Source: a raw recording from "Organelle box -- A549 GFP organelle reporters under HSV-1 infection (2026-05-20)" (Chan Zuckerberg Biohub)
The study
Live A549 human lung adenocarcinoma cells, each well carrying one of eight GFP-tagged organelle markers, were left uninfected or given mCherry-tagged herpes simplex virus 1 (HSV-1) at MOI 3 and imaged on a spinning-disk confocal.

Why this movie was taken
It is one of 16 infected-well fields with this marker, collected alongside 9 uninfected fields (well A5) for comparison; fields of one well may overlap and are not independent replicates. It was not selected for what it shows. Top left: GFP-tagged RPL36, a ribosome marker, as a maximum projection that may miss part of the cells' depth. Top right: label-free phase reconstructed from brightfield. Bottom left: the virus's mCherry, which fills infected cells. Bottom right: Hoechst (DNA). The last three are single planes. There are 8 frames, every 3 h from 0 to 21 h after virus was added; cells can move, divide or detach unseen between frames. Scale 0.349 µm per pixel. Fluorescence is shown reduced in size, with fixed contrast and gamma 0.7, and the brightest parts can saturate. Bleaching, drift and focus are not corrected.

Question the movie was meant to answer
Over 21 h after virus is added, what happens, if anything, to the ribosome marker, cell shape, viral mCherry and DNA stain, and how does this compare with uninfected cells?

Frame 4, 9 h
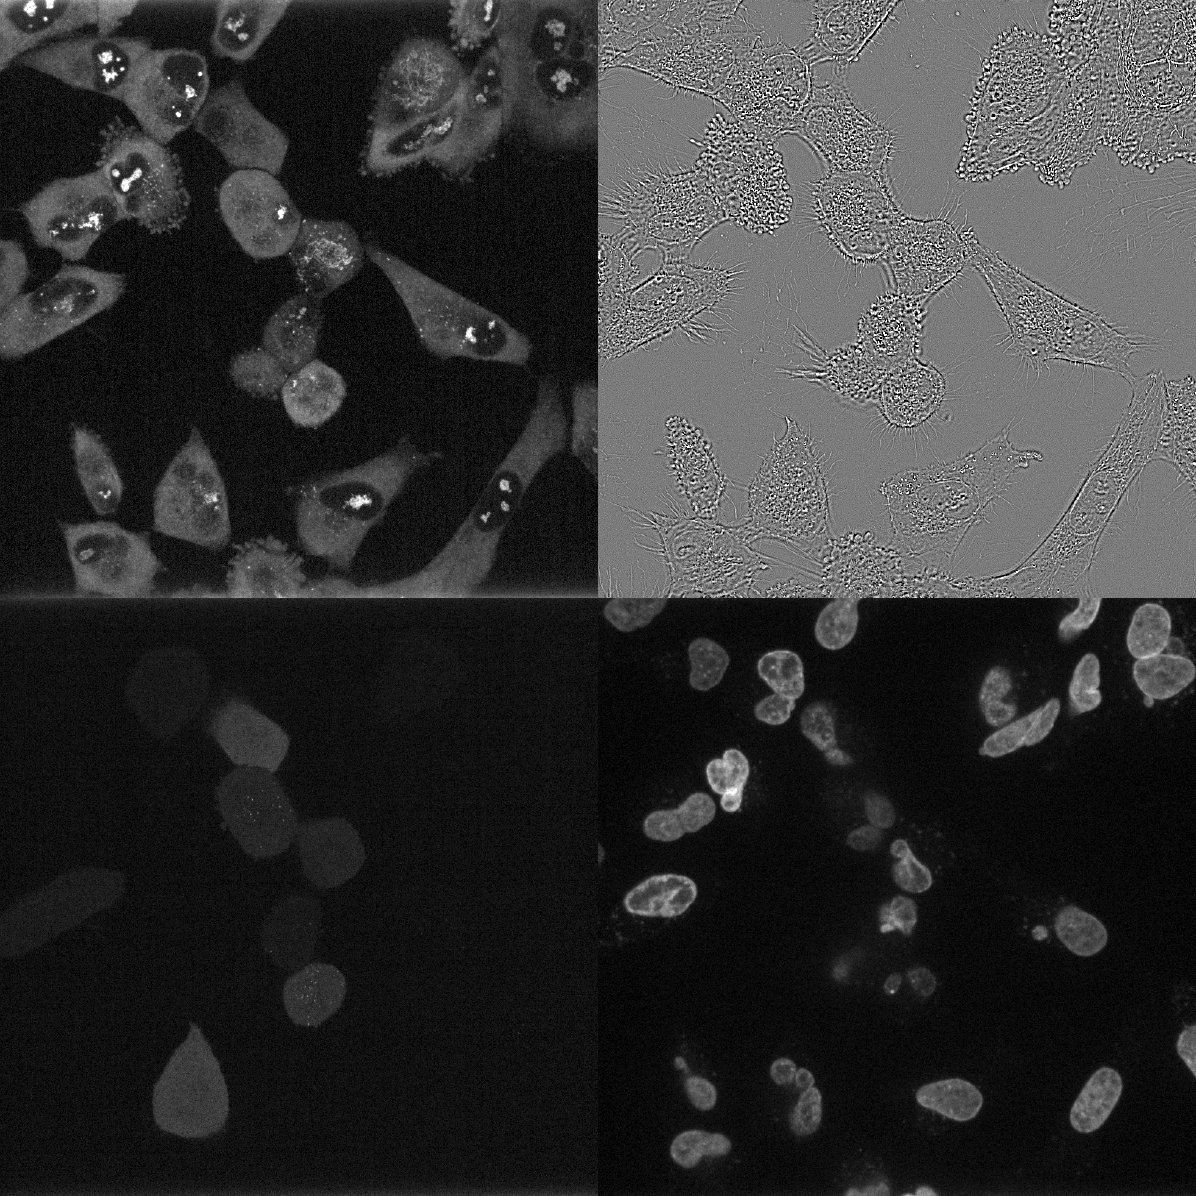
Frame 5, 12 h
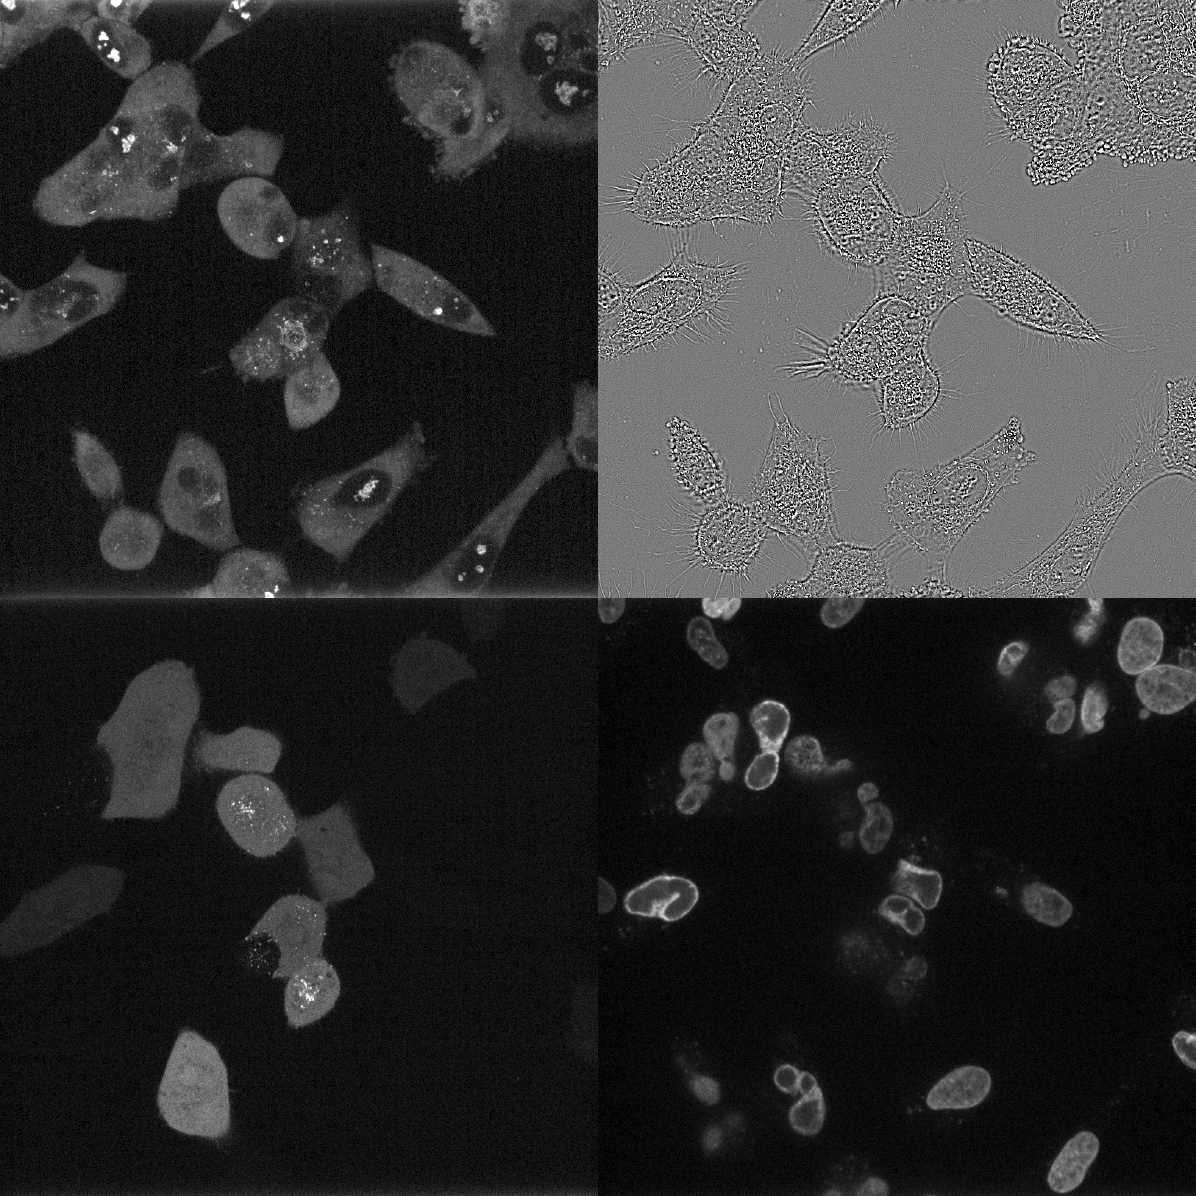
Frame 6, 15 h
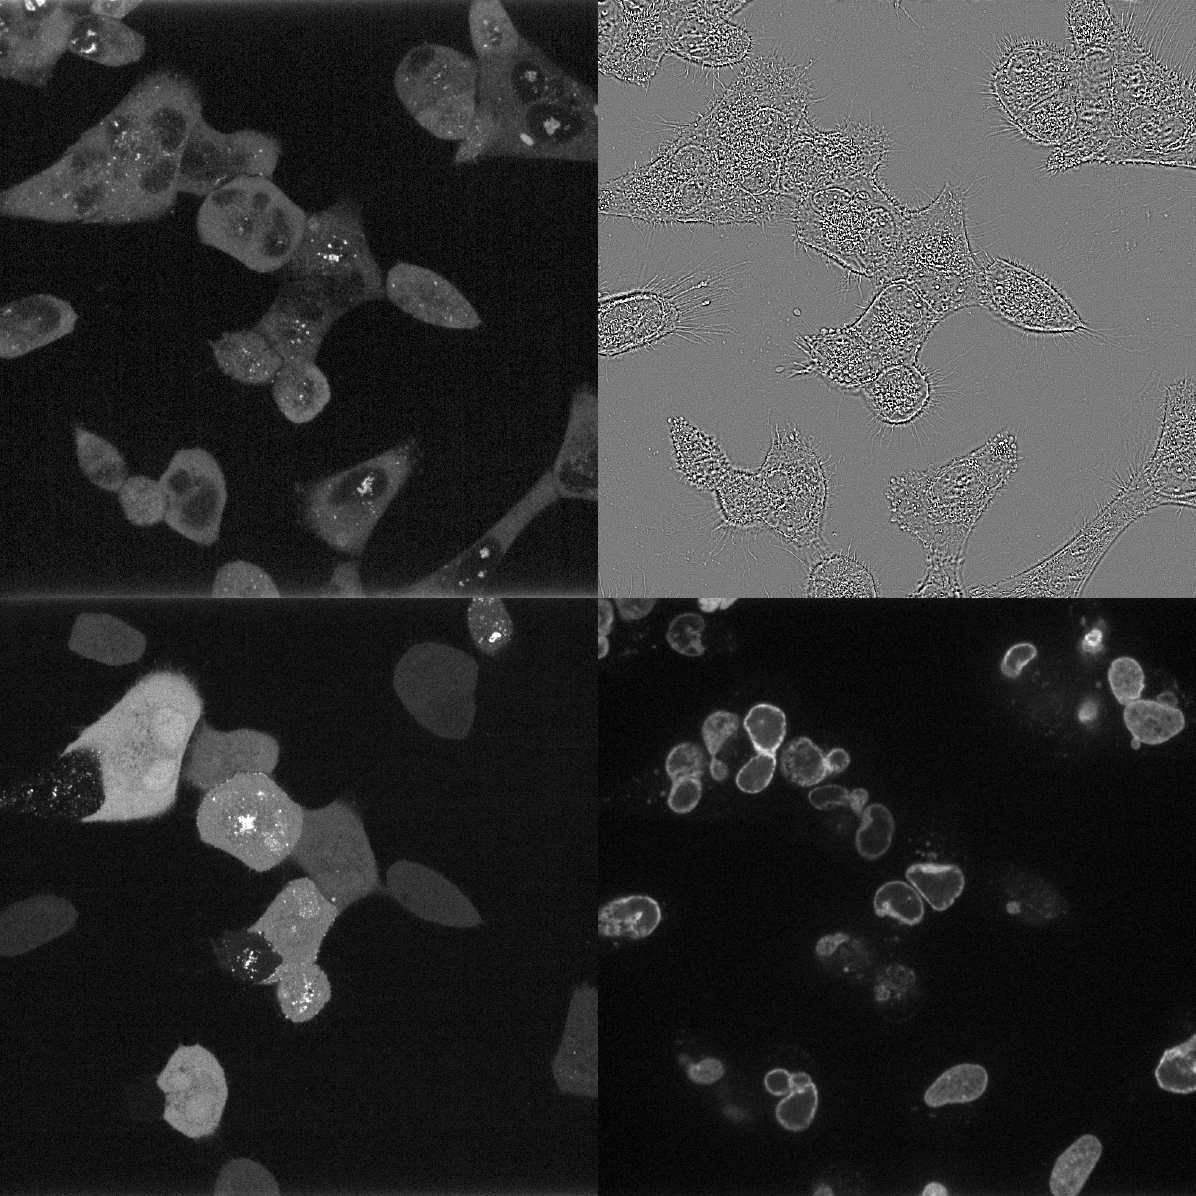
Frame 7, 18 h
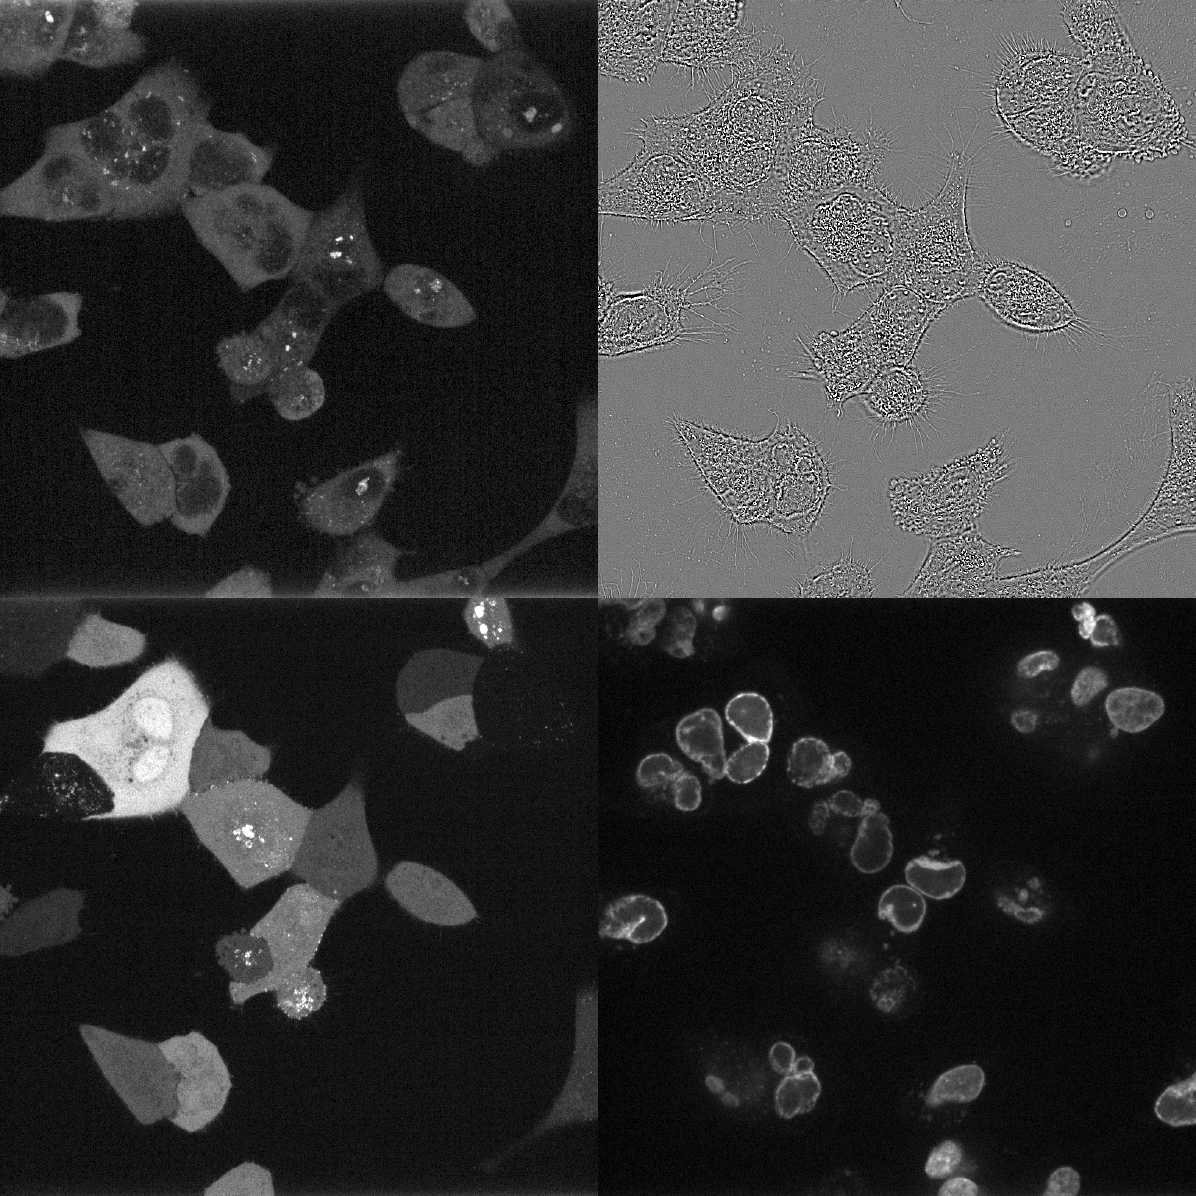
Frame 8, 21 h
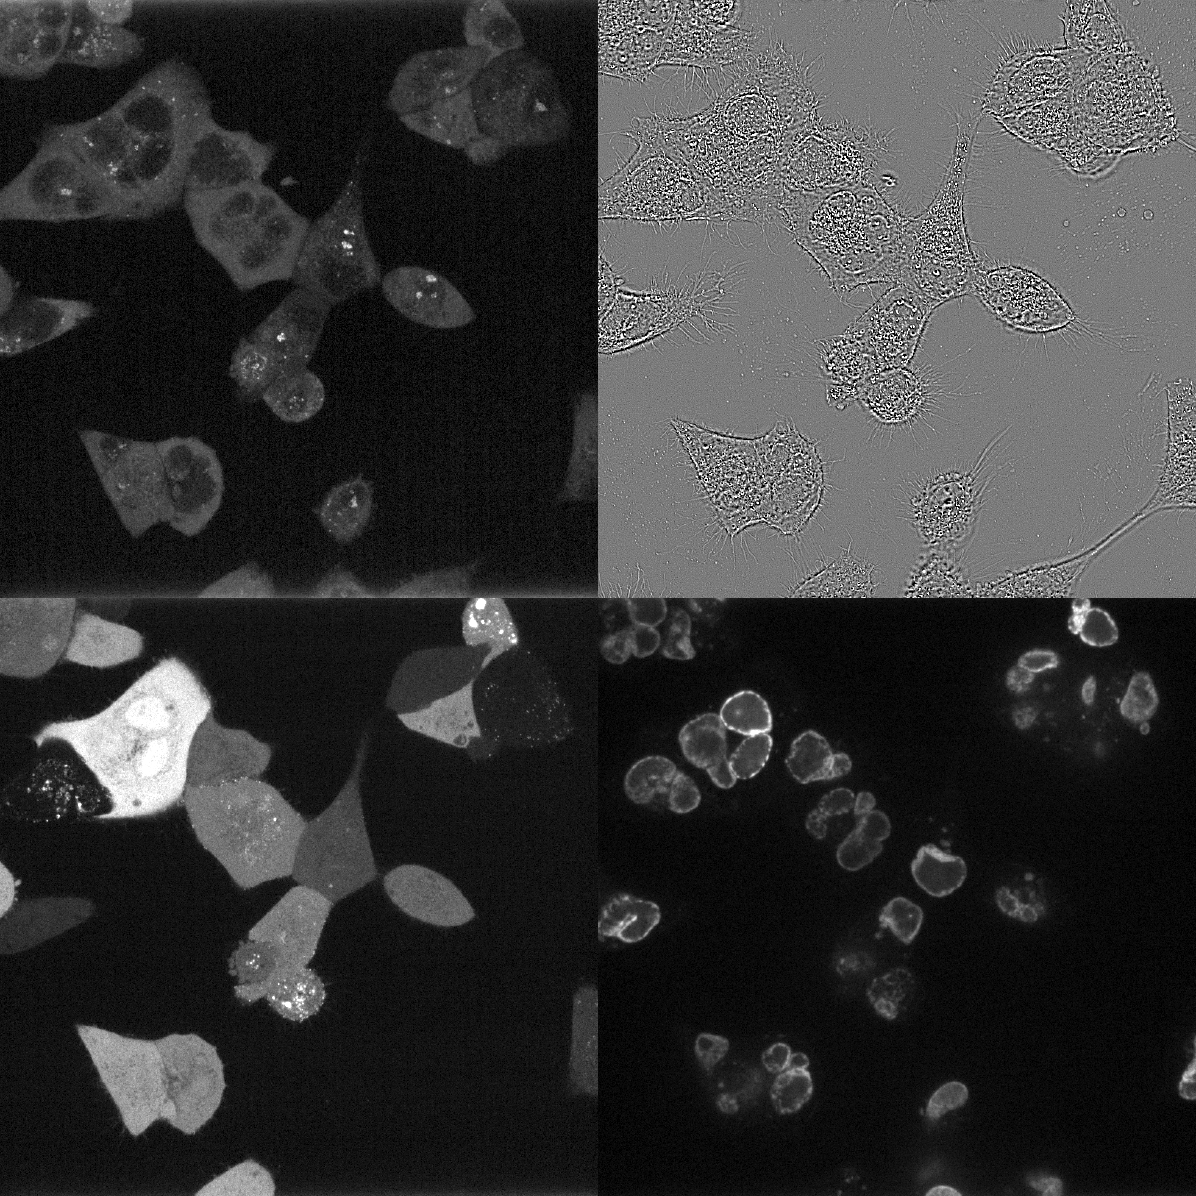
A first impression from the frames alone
The first cell to express viral mCherry appears to peak near 12 h and then fade while later cells overtake it. The upper-middle cell is first above background at 6 h and among the brightest at 9 h. It looks brightest at 12 h and then dimmer at 15-21 h. The cell below it and the upper-left body, which was barely detectable at 9 h, become far brighter, so early onset did not predict final output. The earliest cell may have run down its biosynthesis, been damaged by a high viral dose, leaked protein or entered an abortive course. A rise of the cell out of the single mCherry plane, or bleaching, could also contribute, but uniform bleaching would not explain neighbours rising at the same time.

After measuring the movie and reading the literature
First infected cell levels off, does not fade
The first cell to glow with the virus's red marker reaches a roughly steady level by about 12-15 hours and is passed by most neighbours that lit up later; its apparent fading is not borne out by measurement.

The claim was that the first cell to show viral mCherry peaks near 12 h and then fades while later cells overtake it. Overtaking is real in this field; fading is not. Volume, bleaching, leakage and dose could not be tested, so the cause stays open.

The first cell is faint at 6 h and can be followed by position, nuclei and outline to 21 h. Its background-subtracted median is 103 at 9 h, 194 at 12 h, then 207, 220 and 220. Six patches give 203, 220, 221 and 212 from 12 to 21 h, with standard deviations of 13-20. Against this, one patch falls 7% after 15 h and the in-plane integral falls 8% after 18 h; neither brings the cell meaningfully below its 12 h level. It probably looked dimmer because neighbours brightened (inference).

At 21 h, 6 of 8 other tracked cells in this field are brighter than it and 2 are not. One of them, the upper-left body, contains several nuclei and may be several cells or a fused one. The lower teardrop cell started about as early and ended nearly twice as bright, so early onset did not mean low output. The earliest cells were overtaken in 2 of 3 other infected fields, but in B5_11 an early cell ended among the brightest.

Slowing is not special to the first cell. Aligned to each cell's own onset, median growth is 1.80-fold between 3 and 6 h (24 cells) and 1.11-fold between 6 and 9 h (17 cells), independent of onset. It is not uniform: only 7 of 17 cells are within 10% over the second interval. Of the 8 earliest cells, 5 change by 10% or less between 15 and 21 h, one falls 17%, and two rise; 3 of 16 later cells are also that flat. Only 1 of 27 cells ends more than 10% below its maximum. Onset does not correlate with final level (rho 0.07, 27 cells), but late cells are still rising and cells were hand-picked from one well.

The best description is asynchronous onset followed by slowing toward a level that differs between cells. Exhaustion, leakage, high dose and an abortive course were not measured. mCherry is one plane, so focus, thickness or bleaching balanced by synthesis could flatten the curves; controls have no mCherry.

The record has no paper. The nearest opened study already reports variable lag, slope and total reporter in single HSV-1-infected cells, with some slowing or stopping. Others report onset spread over more than 3 h and dose-dependent onset. Little beyond a longer window in A549 cells is left as new.

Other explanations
1. True decline of E (run-down, leakage, death): about 5%. Against: median and integrated in-plane signal are not below 12 h values; the cell stays attached with visible nuclei; its GFP falls with its neighbours' between 9 and 21 h (E 161 to 103, P 233 to 145, UL 198 to 124; GFP is ribosome-bound, so a weak leakage test). For: 7-8% falls in two of the measures.

2. Bleaching balancing synthesis, giving a false plateau: about 15% as a main cause. Not testable here; steady cells limit only the net change.

3. Focus or shape change in the single plane: likely a small contributor. Area goes 3166 to 4761 px from 12 to 15 h. A thickness change could hide a modest real rise or fall.

4. Identity swap of E: about 5%.

5. UL is a multinucleate or overlapping group and so a poor single-cell comparator: about 50% (several nuclei). Overtaking does not depend on it: 5 of the other 7 cells also pass E.

6. High dose giving early onset and poor output, or an abortive course: untested; cell T (early, and nearly twice E's level) speaks against a general rule.

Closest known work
Nearest: PMC5676043 (opened), HSV-1 CFP reporter in single H1299 lung carcinoma cells. Lag, slope and total vary widely; in about 10% of cells expression slows or stops, largely explained by cell division. Same: heterogeneous single-cell curves, some flattening. Differs: 12 h of imaging and many more cells; here slowing is seen over 21 h and in most aligned cells, and no division was seen in E, though 3 h gaps could hide one. What is left as new is only the longer window in A549 cells, with few cells.

PMC5671993 (opened): HSV-1 mCherry reporter, Vero, MOI 5; onset differs by more than 3 h between cells. Plateau or decline wording was not found.

PMC10901367 (opened): HSV-1 dual reporter in drops; higher dose gives earlier onset. Passages read give detection times, not final level.

PMC8100109 (opened): single-cell poliovirus GFP fitted by sigmoids, or double sigmoids when lysis causes a fall; same curve form, different virus.

PMC6570482 (opened): HSV-1 variability and abortive cells; no onset-versus-final-level result in passages read.

PMC7948757 (opened): HSV-1 stage reporters, asynchronous progress. PMC7326776 (not opened): ICP4 kinetics.

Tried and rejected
Threshold segmentation merged touching cells; the first watershed leaked from E into P at 15 and 18 h; one script failed on an empty region. The multi-seed watershed was used, though at 9 h it caught only 249 px of UL.

B5_11 patches 'left' and 'leftlow' jump between cells and were excluded, as were a dim unchanging B5_4 cell and a B5_11 cell lost after 15 h. These exclusions, and hand selection, could bias the counts.

My earlier statement that each cell rises for roughly 6-9 h and then holds was too strong and was dropped after a check. The onset versus 21 h/15 h correlation was demoted for the same reason.

Control mCherry panels stay at background in all frames. The method can see a fall: six patches in the B5_3 star cell go from mean 493 to 433 between 15 and 18 h, then 449.

Data handling: mCherry is a single plane, not a projection. Out-of-plane movement, size reduction, gamma and compression could flatten or distort modest changes; saturation makes UL a minimum.

